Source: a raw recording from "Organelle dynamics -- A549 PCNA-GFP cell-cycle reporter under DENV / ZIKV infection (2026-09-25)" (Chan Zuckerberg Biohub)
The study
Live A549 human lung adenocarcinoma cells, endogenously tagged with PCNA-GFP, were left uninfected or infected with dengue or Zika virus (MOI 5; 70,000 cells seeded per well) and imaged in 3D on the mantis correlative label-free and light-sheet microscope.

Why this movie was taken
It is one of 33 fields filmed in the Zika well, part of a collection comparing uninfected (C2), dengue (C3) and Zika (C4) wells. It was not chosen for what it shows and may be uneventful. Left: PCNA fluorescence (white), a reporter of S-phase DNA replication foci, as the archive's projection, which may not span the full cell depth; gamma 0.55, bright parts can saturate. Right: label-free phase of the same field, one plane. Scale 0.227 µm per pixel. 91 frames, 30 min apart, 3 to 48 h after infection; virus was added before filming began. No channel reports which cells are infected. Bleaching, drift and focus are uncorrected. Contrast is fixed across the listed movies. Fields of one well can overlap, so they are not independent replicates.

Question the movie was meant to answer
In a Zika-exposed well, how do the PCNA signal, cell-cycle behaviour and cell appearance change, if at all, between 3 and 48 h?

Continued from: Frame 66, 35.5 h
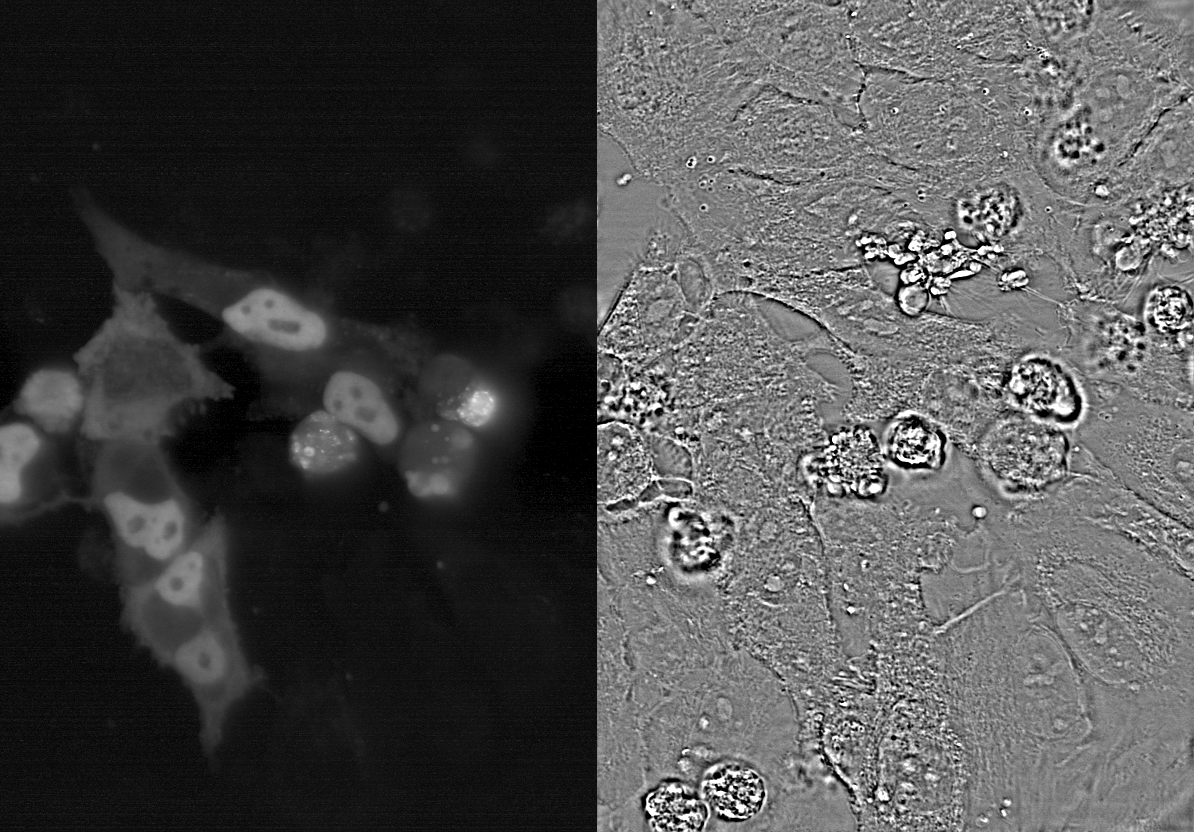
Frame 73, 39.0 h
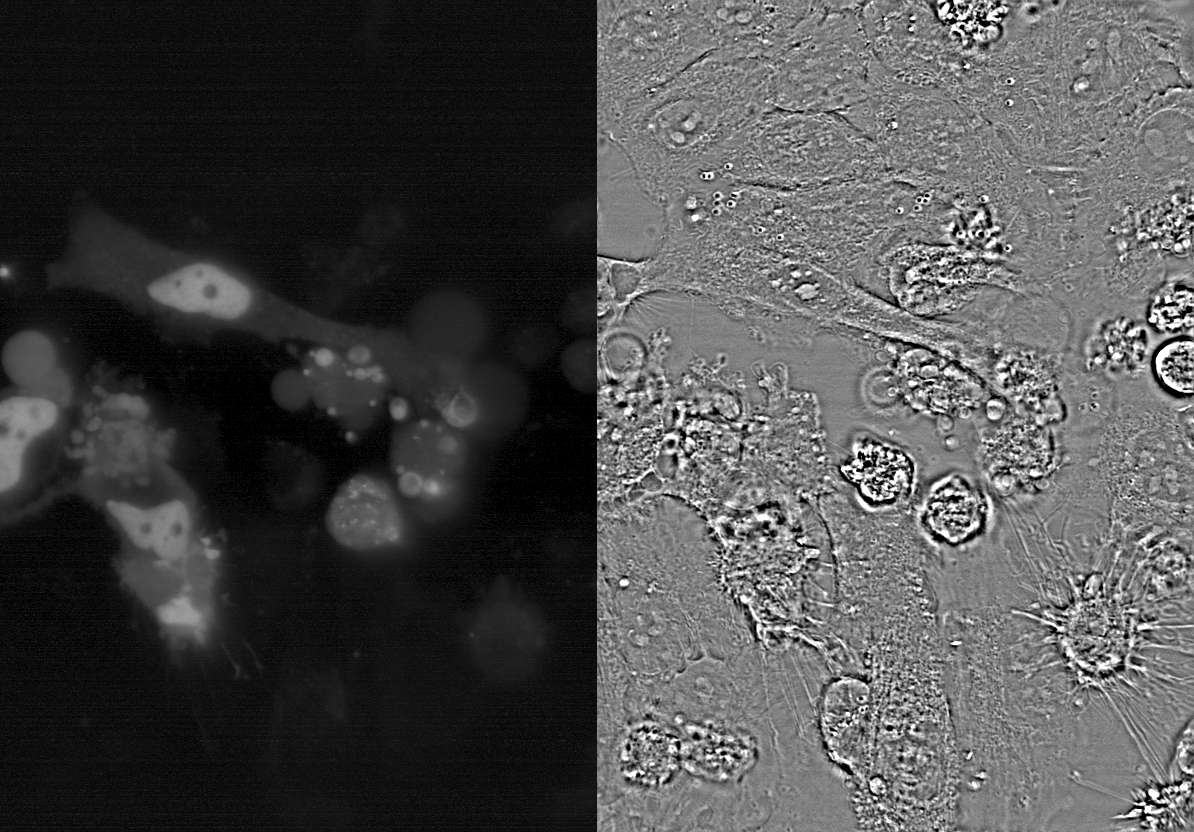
Death spreads through the tagged cells, including ones with no visible replication for hours. The second central daughter keeps a smooth nucleus until 36.0 h, then by 36.5 h its PCNA breaks into a cluster of bodies, as in apoptosis, about 2.5 h after its sister. By 37.0 h beads sit in a diffusely labelled corpse.

The spiky edge daughter, its nucleus by now about twice as rich in PCNA as the cytoplasm, holds its shape until 38.5 h, then blebs by 39.0 h. Beneath it, the cell with the dumbbell nucleus collapses in the same half hour, its PCNA condensing into a bright clump above retraction fibres. The edge daughter's spherical sister has not divided in over 3 h, supporting death rather than mitosis. The upper 13 h corpse loses its bright core by 36.0 h while a pale PCNA-filled balloon swells nearby, suggesting leakage in secondary necrosis.

Some untagged cells still divide: one at 36.0 h is pinched between two separated bars of chromosomes, as in late anaphase, and another has rounded nearby by 37.0 h. Others contract or bleb from 38.5 h. The lobed nucleus and the upper cell stay smooth and intact; the upper cell, never seen replicating, outlives many that were. Late Zika killing is plausible, still unproven.

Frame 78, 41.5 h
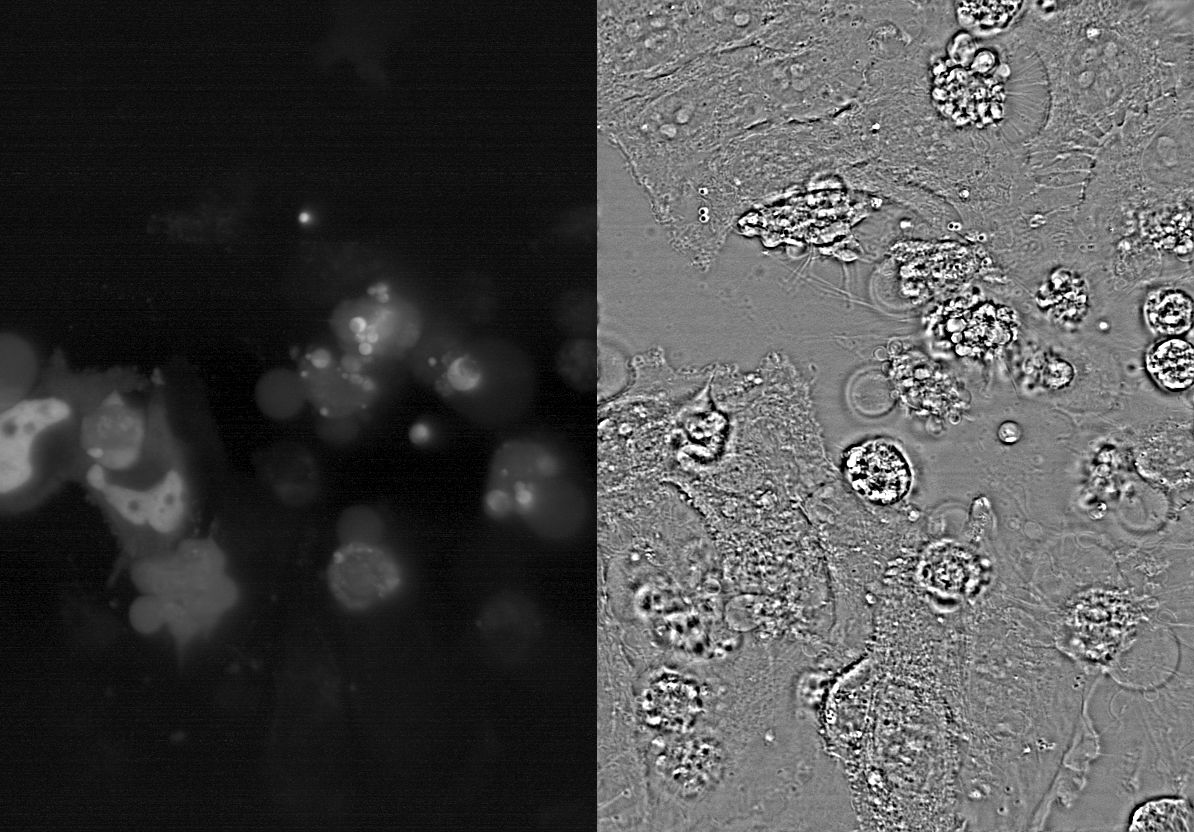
The last long-lived central cell now dies, so staying out of S phase only delayed its death. The upper cell kept a smooth, nucleolus-bearing nucleus for over 37 h. Its trailing end draws in at 40.5 h, and by 41.0 h it has collapsed toward its anchored end, its PCNA splitting into bright beads by 41.5 h, as in apoptosis.

The collapsed dumbbell cell loses its bright clump by 40.0 h and fills with even PCNA, suggesting its nuclear fragments leak. Corpses also swell pale blisters: one of the central daughters by 41.0 h, and the untagged spiky cell, whose faint PCNA fades. These fit secondary necrosis, with failing membranes.

The lobed nucleus stays free of foci. The PCNA-poor zone beside it, present for hours, now indents it into a deep crescent from 40.0 h, and one horn of the crescent swells into a small bulb, as if a fragment of nucleus were being pinched off. A growing perinuclear compartment or a neighbour's pressure could do this. Untagged cells break into blebs at 39.5 and 41.5 h, widening the gap, and no clear division is seen. Late Zika killing remains plausible, though flat cells persist.

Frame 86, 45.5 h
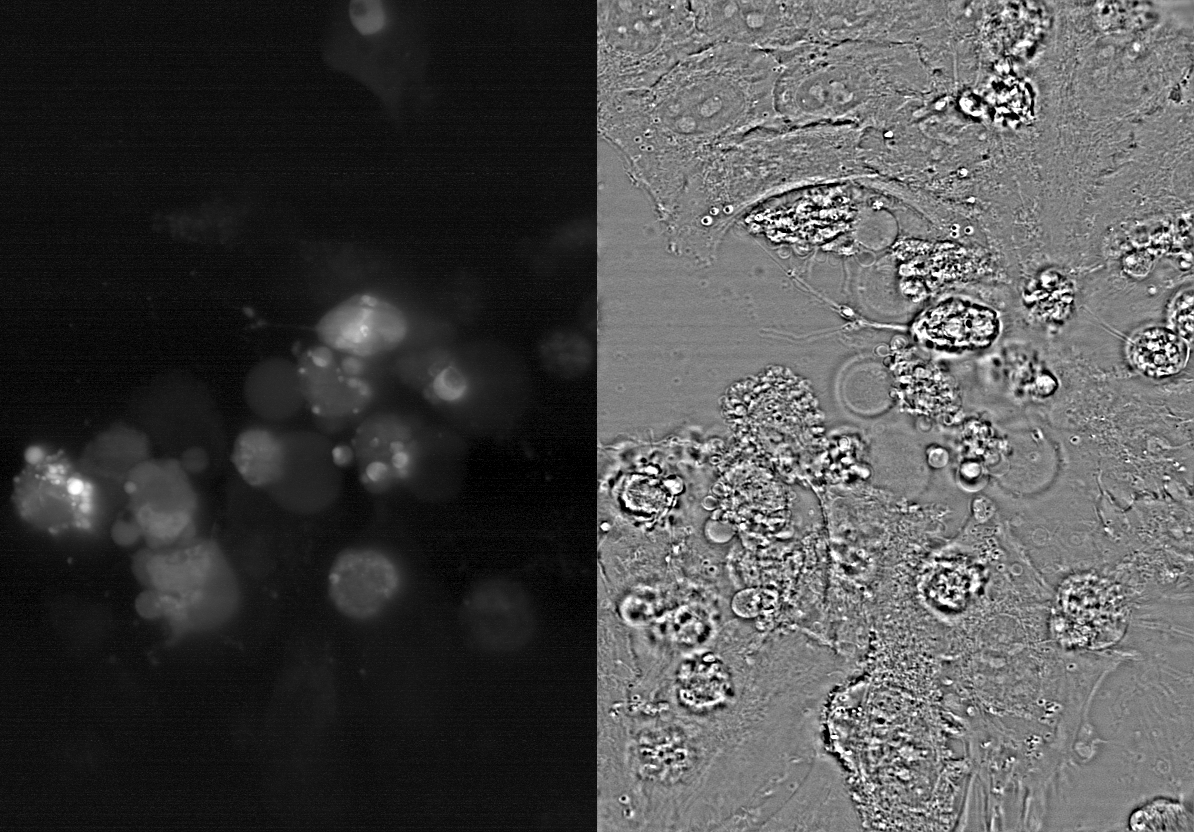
The last clearly intact PCNA-rich nuclei in the lower group fail within the same half hour, both by condensation. At 43.0 h, the lobed nucleus and one at the field edge are both smooth, nucleolus-bearing and bent around PCNA-poor zones. By 43.5 h the edge cell blebs and its PCNA condenses, separating into bright beads by 44.0 h, as in apoptosis. The lobed cell contracts into one rounded body at the same time. Its nucleus shrinks to about half its area by 43.5 to 44.0 h while its PCNA grows about 1.6-fold denser and granular, then fades until, by 45.5 h, PCNA is nearly even through the blistered body. Condensation followed by leakage matches the dumbbell cell and suggests apoptosis running into secondary necrosis. In other work, Zika also causes vacuole-associated, paraptosis-like death (PMC6971992), but the shrinkage here argues against that as the only route.

The upper central corpse becomes a compact, largely diffuse lens by 42.0 h, its beads probably leaking. Flat untagged cells with clear nucleoli persist in the upper sheet, so killing is extensive but incomplete, and still not attributable to virus here.

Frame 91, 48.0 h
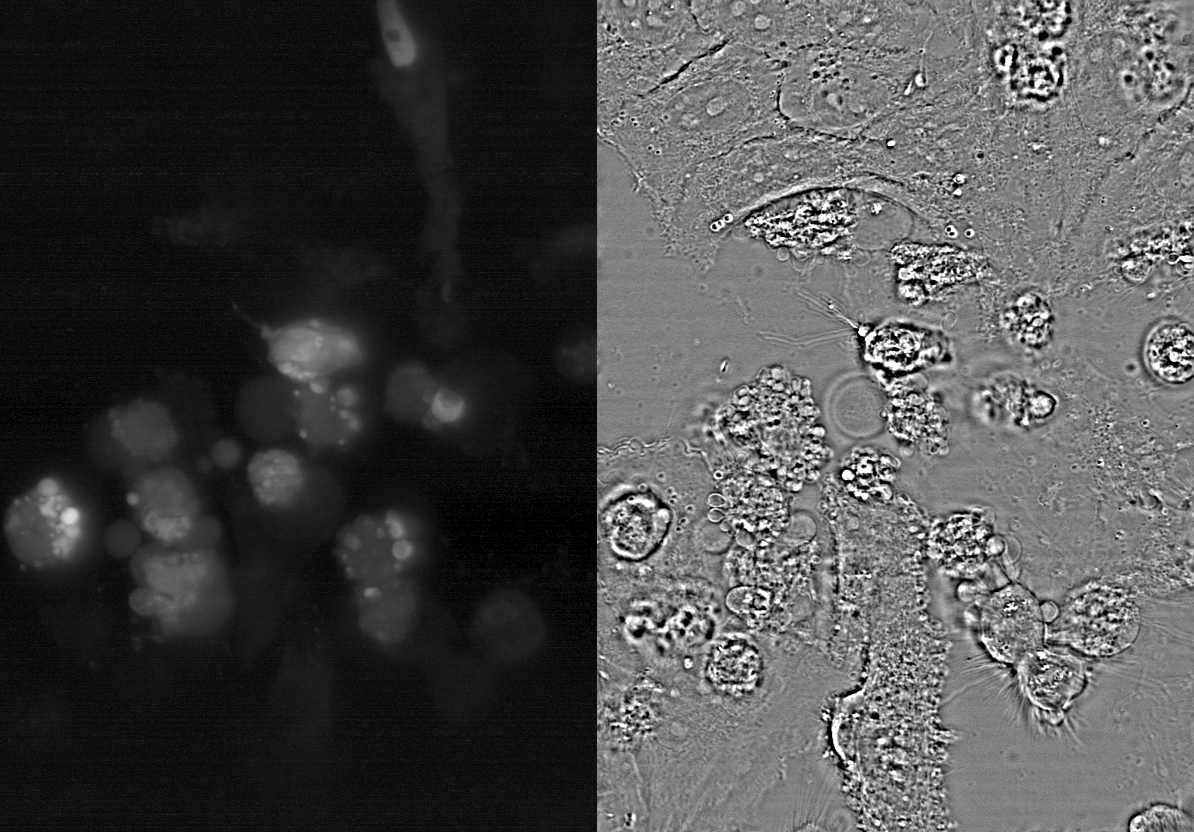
By 48 h the surviving cells are still adherent and active, but none shows replication foci. The tagged cell entering from the sheet's far edge keeps a smooth PCNA-rich nucleus with dark nucleoli, so it is outside S phase, and trails a long thin tail, probably while migrating. Flat untagged cells with clear nucleoli also persist nearby.

Beneath the corpses, a spread granular untagged cell pulls in to a dome with retraction fibres by 47.5 h and is two rounded, blebbing bodies by 48.0 h. Division is plausible, as in earlier pairs, but without re-flattening death cannot be excluded. A beaded central corpse shifts toward it in the same half hour, perhaps dragged by its contraction, and that corpse's pale blister disappears, having burst or detached.

Other corpses change little. Overall, replication and division continued through the first day, before widespread death; only comparison with the uninfected well can test Zika's role.

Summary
PCNA, the clamp that holds DNA polymerases on DNA, gathers into foci in S phase, disperses through the nucleus in G2 and fills the cell once the envelope opens in mitosis. In this Zika-exposed A549 field, tagged cells ran this sequence repeatedly during the first day. They entered mitosis at about 6, 8, 13, 20 and 25.5 h, after G2 phases of about 1 to 2 h. One cell had an S phase of about 12.5 h (6 to 18.5 h) and still divided. Other cells stayed smooth, outside visible S phase, including one for over 37 h.

Deaths of untagged cells appeared from 17.5 h and became more frequent from about 26 h. Two sisters that had just lost their replication foci died together at 31.5 h, followed by non-replicating tagged cells between 34 and 45.5 h. PCNA condensed, usually into bright beads, as in apoptosis, then often became diffuse as corpses leaked and blistered. At 48 h, flat untagged cells and one smooth tagged nucleus remained.

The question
The movie answers this partly. It clearly shows the change within this field: S-phase foci and division early (3.0, 12.5, 22.5 h), then blebbing, PCNA-filled corpses, gaps in the sheet and no visible foci (35.5, 48.0 h). Cell-cycle progress showed no general block in the first day; later loss of S-phase nuclei largely reflects death of the few tagged cells. Untagged cells were still probably dividing at 31 to 32 h and clearly at 36 h, with a possible division at 48 h.

The movie alone cannot attribute this to Zika. Two uninfected fields of the experiment kept nearly intact sheets, with only isolated dying cells and with foci and divisions continuing late, while a second Zika field developed similar corpses and gaps. That favours a Zika-well effect over normal turnover, but infection is unmarked, few cells are tagged, and one well per condition cannot exclude well-to-well differences.

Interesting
1. The 13 h sisters entered S phase nearly together and their foci faded by about 29 h in one and by 31 h in the other, after 12 to 14 h of replication. Both died within the same half hour, before mitosis. Shared infection, inherited DNA damage or a failing G2 could explain this. The synchrony is clear, the cause uncertain. Track sister pairs in all wells with γH2AX, caspase and viral-RNA reporters.

2. Round, PCNA-poor zones lay beside several nuclei and bent them: at the dumbbell's neck from about 20 h, then in an edge daughter from 28 h and beside the lobed and field-edge nuclei later. The edge daughter's zone was granular in phase, and its nucleus was a cap that held little extra PCNA at first. Bent nuclei around such zones recur in the second Zika field and were not evident in the uninfected ones. In other work, Zika replication vesicles cluster on one side of the nucleus in A549 cells (PMC13288479). The zones are clear, their identity a guess; stain NS3, double-stranded RNA and ER.

3. Daughters of the division near 8 h had rounded nuclei at 9.5 h that became lobed and dumbbell-shaped afterwards. The dumbbell's thin bridge lasted until about 32 h, and no foci were seen before death. Deformation by cytoplasmic forces fits best, but a chromatin bridge is possible. Lobed nuclei that replicate occur in an uninfected field, so shape alone does not explain the lack of S phase. Use histone, lamin and p21 reporters.

